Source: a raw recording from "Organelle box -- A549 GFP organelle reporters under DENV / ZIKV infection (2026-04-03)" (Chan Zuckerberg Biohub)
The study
Live A549 human lung adenocarcinoma cells, each well carrying one GFP-tagged organelle marker, were imaged in 3D every 6 h on a spinning-disk confocal, either uninfected (two wells) or after adding dengue or Zika virus.

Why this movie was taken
It is one of 9 dengue fields with this marker, part of a systematic collection for comparing organelles across conditions; nobody chose it for what it shows. Left: GFP-MAP1LC3B, a marker for autophagosomes, as a maximum projection that may not span the cells' whole depth (gamma 0.7; the brightest parts can saturate). Right: label-free phase of the same field, one plane, reconstructed from brightfield. 0.352 µm per pixel. Only 4 frames, at 0, 6, 12 and 18 h after the first; filming began a few hours after virus was added, exact delay and dose not given. No channel reports which cells are infected. Cells can move, divide or detach unseen between frames. Bleaching, drift and focus are uncorrected. Fields of one well may overlap and are not independent replicates. Uninfected and Zika movies share the layout and fixed contrast.

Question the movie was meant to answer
Do the distribution and brightness of GFP-MAP1LC3B, and the cells' shape and number, change over 18 h in a dengue-virus well, and does any change differ from uninfected wells?

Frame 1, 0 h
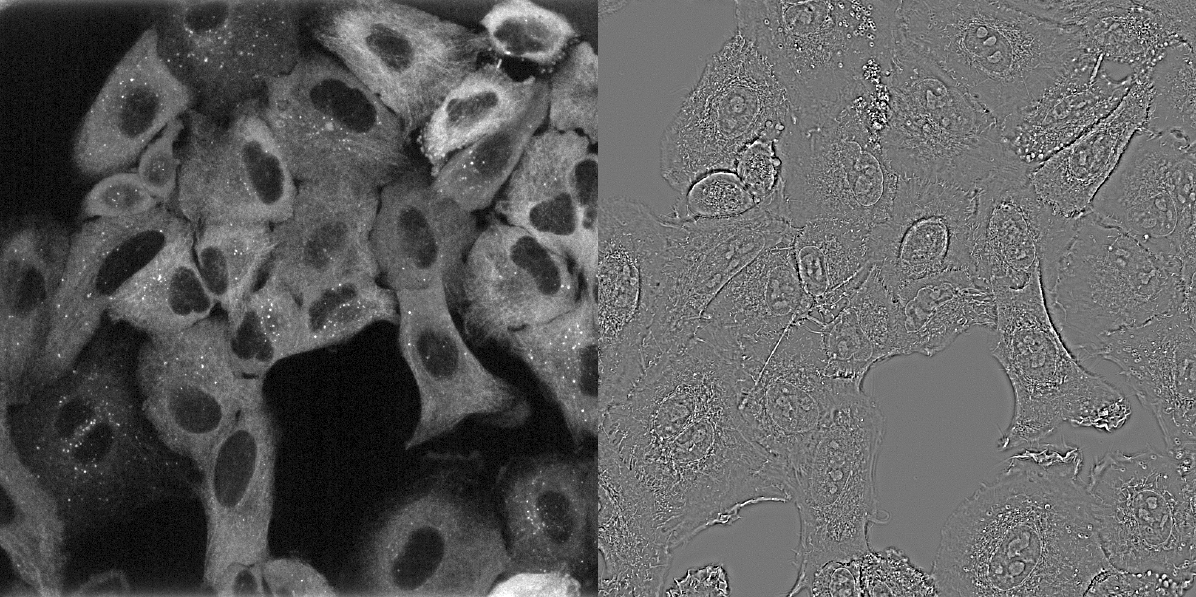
The A549 cells here carry a GFP tag on LC3B, a protein that normally cycles between a soluble cytosolic pool and a lipid-anchored form on autophagosome membranes. Autophagosomes enclose cytoplasm and organelles, then fuse with lysosomes, where acidity dims GFP and enzymes degrade the cargo. The number of puncta therefore reflects the balance between formation and clearance, not autophagic flux itself. In other work, dengue virus, which replicates on remodelled ER membranes, has been found to induce autophagy and lipid-droplet breakdown while restraining ER-phagy. The experiment asks whether that shifts LC3B over 18 h.

At this early stage most LC3B is diffuse in the cytoplasm and largely kept out of the nuclei. Many cells also hold small bright puncta, probably autophagosomes, ranging from almost none to dozens, some gathered beside the nucleus. The faint fibrous texture in several cells may reflect LC3B's known affinity for microtubules. Overall brightness varies between neighbours, probably through expression and cell thickness. Most cells are flat, spread and in contact, with clear nucleoli in phase and open gaps between groups; a few are compact or rounded. Nothing here identifies infected cells, and since virus was added hours earlier, this is not a true pre-infection baseline.

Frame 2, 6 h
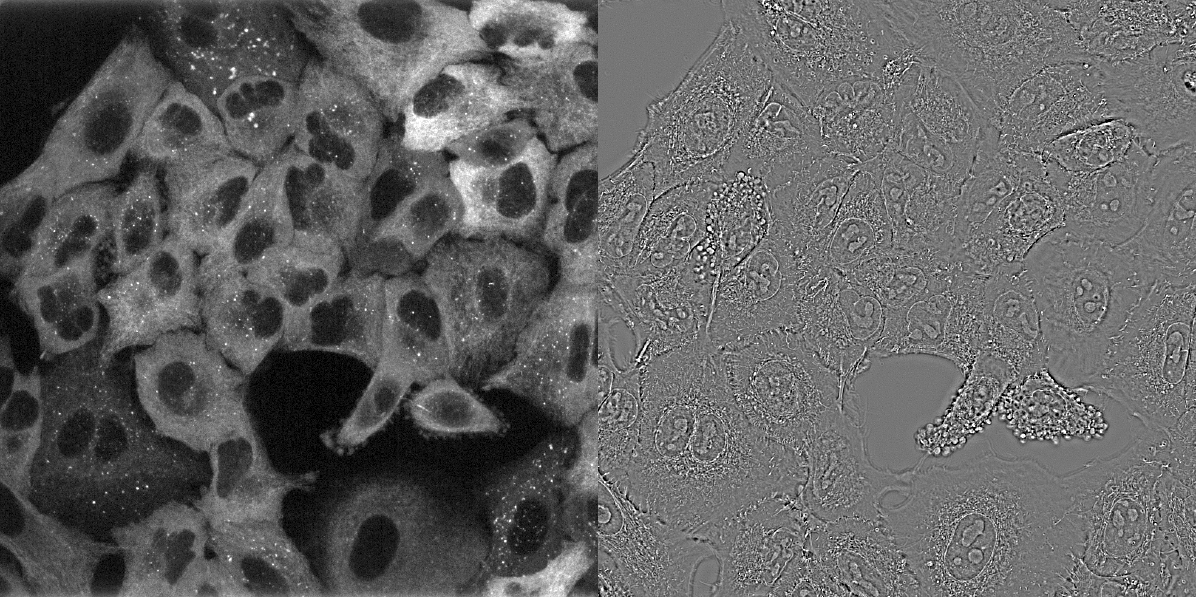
The A549 sheet has become more crowded without an obvious field-wide shift of LC3B onto autophagosomes. More, smaller cells now pack the centre, so division, and perhaps migration from outside the field, has probably outpaced loss, although no mitosis was caught. Two adjacent compact cells with knobbly surfaces now sit at the edge of the gap, where a spread cell stood before. They could be daughters re-spreading after division or blebbing, stressed cells; both keep cytoplasmic LC3B and a darker nucleus, so death is not established.

LC3B stays mostly diffuse, but a few cells, notably at the upper edge and lower right, hold larger or brighter puncta. Those may be merged or accumulating autophagosomes, through greater formation or slower clearance. In the dim binucleate cell, puncta once clustered between the nuclei are now scattered, consistent with turnover or transport. With neighbours differing this much and infection unmarked, none of this can be assigned to dengue.

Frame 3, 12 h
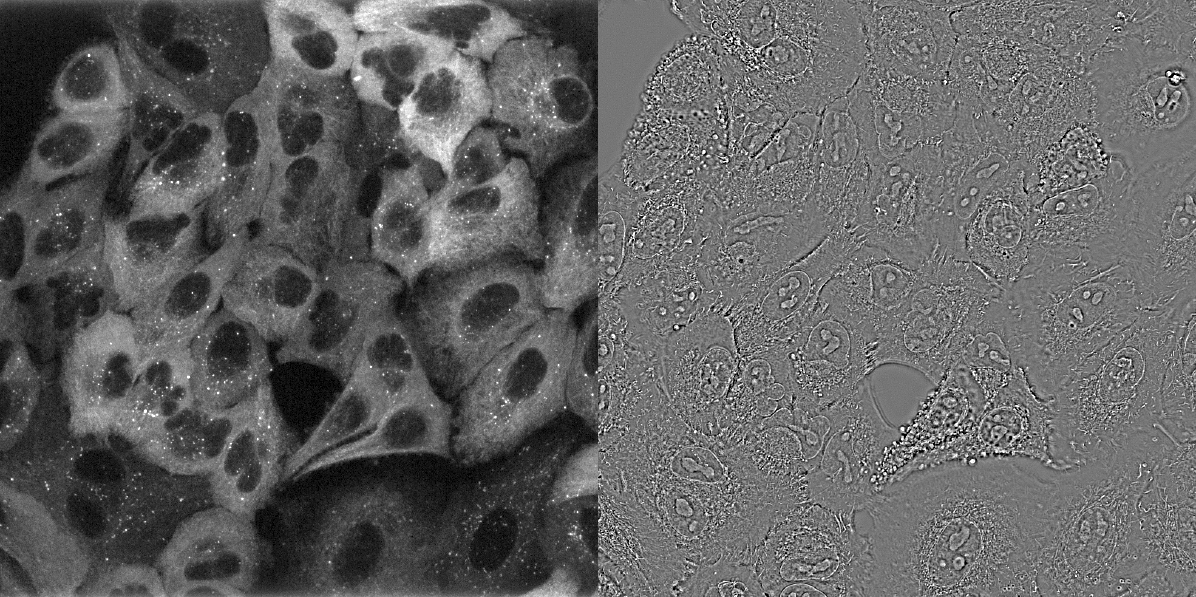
The A549 sheet is closing its gap, now about 25 µm across, and the two knobbly cells have survived and spread further. They lie side by side with intact nuclei and long, tapering extensions along the narrowed opening. Their LC3B outlines look smoother, but phase still shows beads along their free edges, densest on the cell nearer the gap, so re-spreading is incomplete. Daughters settling after division fit better than lethal blebbing, though lingering stress remains possible. At the sheet's upper-left border, two compact cells with similarly beaded edges occupy the place of one spread cell, probably another division missed between frames.

LC3B remains mainly diffuse, with autophagosome-like puncta redistributed among cells rather than rising everywhere. The large, bright puncta in the upper-edge and lower-right cells have mostly faded or dispersed, which argues against steady accumulation there; clearance, transport or a changed imaging depth could explain it. Meanwhile, puncta are prominent in a crowded group at lower left, and the cell right of the re-spreading pair has some gathered beside its nucleus, perhaps carried inward along microtubules. Nothing yet points to a dengue-specific response.

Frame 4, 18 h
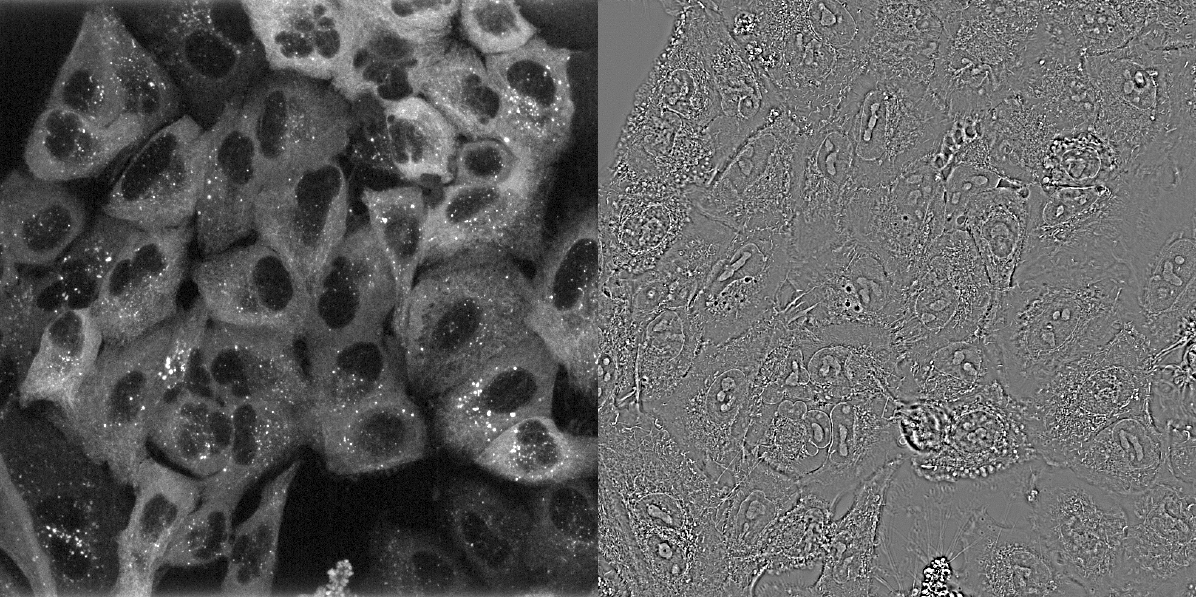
LC3B has shifted toward larger, brighter puncta in many A549 cells, the broadest change since 12 h. Bright puncta per cell area rise by about 60%, and those of at least 2 µm² go from about 40 to 100. The cell right of the re-spreading pair now holds a cluster of large ones beside its nucleus while its diffuse LC3B stays level; the compact cell below it, the lower-left group and the dim lower-left cell are similar. Autophagosomes or LC3B-positive autolysosomes are probably forming faster, clearing more slowly or merging. Four uninfected fields show no comparable rise, though they became as crowded, so crowding alone is a weak explanation. In other A549 work, dengue raised LC3 puncta, mainly through blocked degradation by 36–48 h [PMC8540618]; the mechanism here is untested.

The original gap has closed, but ground below it, where a large dim cell lay, is bare. Straight fibres resembling retraction fibres fan across it from a compact, granular, LC3B-bright body at the field edge: a cell pulling in, probably dying, perhaps the dim cell itself. That cell may instead have shifted toward its dim neighbours. One of the re-spreading pair remains spread; a wrinkled body beside it lacks a matching LC3B shape, so its partner's fate is unclear.

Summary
A549 cells keep LC3B in a soluble pool and recruit it, lipid-anchored, onto autophagosomes, which fuse with lysosomes where GFP dims. Puncta therefore report formation minus clearance, not flux. At 0 h LC3B was mostly diffuse, with cell-to-cell differences in puncta and open gaps between cells. By 6 h more, smaller cells packed the centre, probably through unseen divisions and migration. A few cells held larger puncta, and two knobbly cells sat at the gap edge. At 12 h the gap had narrowed, the pair had spread further though still beaded, and bright puncta had faded in some cells while appearing in others, so there was turnover or redistribution rather than steady accumulation. At 18 h larger, brighter puncta were present in many cells, often beside the nucleus, while diffuse LC3B persisted. That gap was closed, but other ground lay bare where a large dim cell had been, beside a compact, granular cell body with probable retraction fibres. Most cells stayed attached with intact nuclei, so no widespread cell death was visible.

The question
This movie, set beside uninfected fields, answers it in part. LC3B distribution changes: bright puncta go from about 3 to 4 to 7 per 1000 µm² of cell area at 0, 12 and 18 h, and puncta of at least 2 µm² from about 20 to 40 to 100. Individual cells fluctuate before 12 h. A second field of the same dengue well rises similarly (3 to 7), already by 12 h. Four uninfected fields from two wells end at 2–4 per 1000 µm², none with a comparable rise, although they became about as crowded. Median diffuse brightness falls about a tenth, within the uninfected range. Cells number roughly 34, then about 45 from 6 h on, and become more compact; loss looks limited and local. Compact, beaded cells and lobed nuclei also occur in uninfected wells, so neither marks infection. The late puncta rise therefore differs from controls and fits a dengue effect, but it comes from two non-independent fields of one dengue well with infection unmarked. Well-to-well differences are not excluded; per-cell counts across replicate wells are needed.

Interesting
1. At 18 h, punctate cells include neighbours, such as the lower-right pair and lower-left group. Local infection, shared ancestry or local conditions could cause this. The grouping is visible, but its cause is unknown. In other A549 work, dengue mainly blocked autophagic degradation by 36–48 h, with earlier flux undetermined [PMC8540618]. Stain for dengue NS3 or double-stranded RNA and test spatial correlation; add bafilomycin A1 to separate faster formation from slower clearance.

2. Many cells have lobed or multiple nuclear profiles, conspicuous at 6 h and along the upper edge at 18 h. Uninfected fields show them too, so a dengue cause is not needed. They could mean failed cytokinesis, abnormal mitosis or A549 aneuploidy; some may be overlapping cells or LC3B-excluding vacuoles. Moderately sure of the shapes, unsure of origin. Use DNA and lamin stains and ten-minute imaging.

3. The knobbly 6 h pair had spread further by 12 h, yet at 18 h a wrinkled body without a matching LC3B shape lay beside the one cell still clearly spread. It could be a dying partner, or a rounded cell above the projected depth, perhaps entering mitosis. Low confidence. Follow with frequent imaging through the full cell height, a DNA dye and a caspase reporter.

